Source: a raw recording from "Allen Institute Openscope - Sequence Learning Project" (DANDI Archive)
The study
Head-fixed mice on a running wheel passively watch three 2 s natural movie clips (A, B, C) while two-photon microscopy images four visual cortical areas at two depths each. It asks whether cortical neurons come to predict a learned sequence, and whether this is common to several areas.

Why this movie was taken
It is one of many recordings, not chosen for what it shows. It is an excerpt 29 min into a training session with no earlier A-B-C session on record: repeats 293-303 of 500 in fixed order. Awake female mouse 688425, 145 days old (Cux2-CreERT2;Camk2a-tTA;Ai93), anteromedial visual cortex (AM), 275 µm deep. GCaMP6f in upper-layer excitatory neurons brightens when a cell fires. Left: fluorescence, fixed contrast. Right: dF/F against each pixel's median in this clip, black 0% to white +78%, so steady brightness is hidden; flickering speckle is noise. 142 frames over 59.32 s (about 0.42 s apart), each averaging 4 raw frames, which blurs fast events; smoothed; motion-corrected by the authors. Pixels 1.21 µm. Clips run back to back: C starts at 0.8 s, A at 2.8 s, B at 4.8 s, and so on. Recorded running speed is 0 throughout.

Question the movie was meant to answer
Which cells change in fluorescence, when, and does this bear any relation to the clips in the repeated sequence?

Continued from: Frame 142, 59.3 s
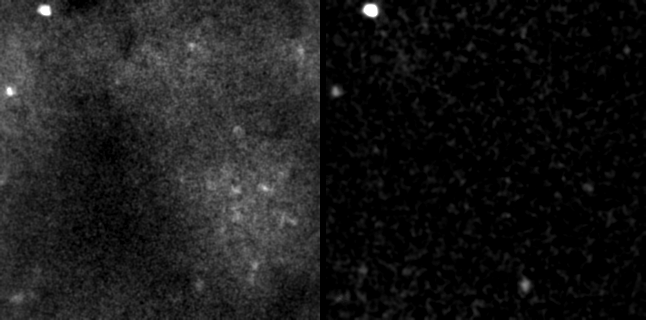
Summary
Excitatory neurons in AM combine visual input with ongoing cortical activity, and GCaMP6f turns their spiking into brightness that outlasts it. As the still mouse watched A-B-C recur, small, changing sets of neurons fired while most stayed near baseline. Bursts usually lasted about one to two seconds and often crossed clip switches.

Within this turnover a minority kept a place in the sequence. One neuron fired in eight of ten As (10.5, 15.6, 21.5, 27.8, 33.7, 39.5, 51.7 and 57.6 s), after the first usually peaking 0.6-1.0 s into the clip; it missed those at 2.8 and 44.9 s. An edge cell peaked early in six As (3.4 to 27.3 s, then 57.2 s), and another fired mid-to-late in the last five (34.5 to 58.5 s). A far-side cell rose about 1 s into each of the first five Cs (1.7 to 26.1 s), and an edge cell 1.1-1.3 s into four Cs (26.1, 44.2, 50.1, 56.0 s). The neuron that dominated the first C was the same one that burst around the last Bs (41.7, 47.1, 54.3 s). It also fired in A (28.6 s), so it is the most active cell but not clip-specific.

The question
Largely answered for this minute. Scattered neurons change one by one and no clip recruits the population, but some cells bear a clear relation to the sequence. Of 36 sites that brightened at least three times, ten kept their phase of the 6 s cycle more closely than independently shifted cycles allow (p < 0.01), where chance predicts fewer than one; two of them overlap in one diffuse patch and some are weak. The same test on this mouse's random-order recording found one or two of 46. The A neuron is the best case (10.5 to 57.6 s). The dominant neuron, its two neighbours active in C (42.9, 50.1, 56.4 s) and a first-half B cell (5.5, 12.2, 18.5, 24.4, 31.1 s) are loose at best. With a fixed order, drive by a scene, anticipation and a learned rhythm cannot be separated.

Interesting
1. The A neuron responds strongly in most As yet skips two, and its onset varies by several hundred milliseconds. In V1, repeated natural movies evoke sparse episodes that are precise in time but unstable in strength across weeks (PMC8397750). Confidence is high in the A link here and low in its cause: early-A drive, or in some cycles spikes late in C. Omitting or shuffling A, with faster imaging, would test it. In two later recordings of this mouse a soma at the matching place rarely followed A, so the link may not last.

2. The recurring cells change over the minute. The far-side C cell weakens after the first Cs (1.7 to 26.1 s), while the late-A cell grows (34.5 to 58.5 s). Adaptation, arousal, drifting excitability or learning could each do this. Confidence is moderate in the change and low in its cause. Responses across all 500 repeats, compared with pupil size, would help.

3. One neuron lit up together with curved and beaded processes in a single frame at 35.3 s, and the processes faded before the body. Nearby structure did not shift, and in another day's recording of this mouse a similar body and curved process brightened together several times. A burst spreading into dendrites, perhaps with dendritic calcium spikes, fits. Confidence is moderate that it is one cell and low on the mechanism. Fast volumetric imaging with a sparse structural label would resolve it.

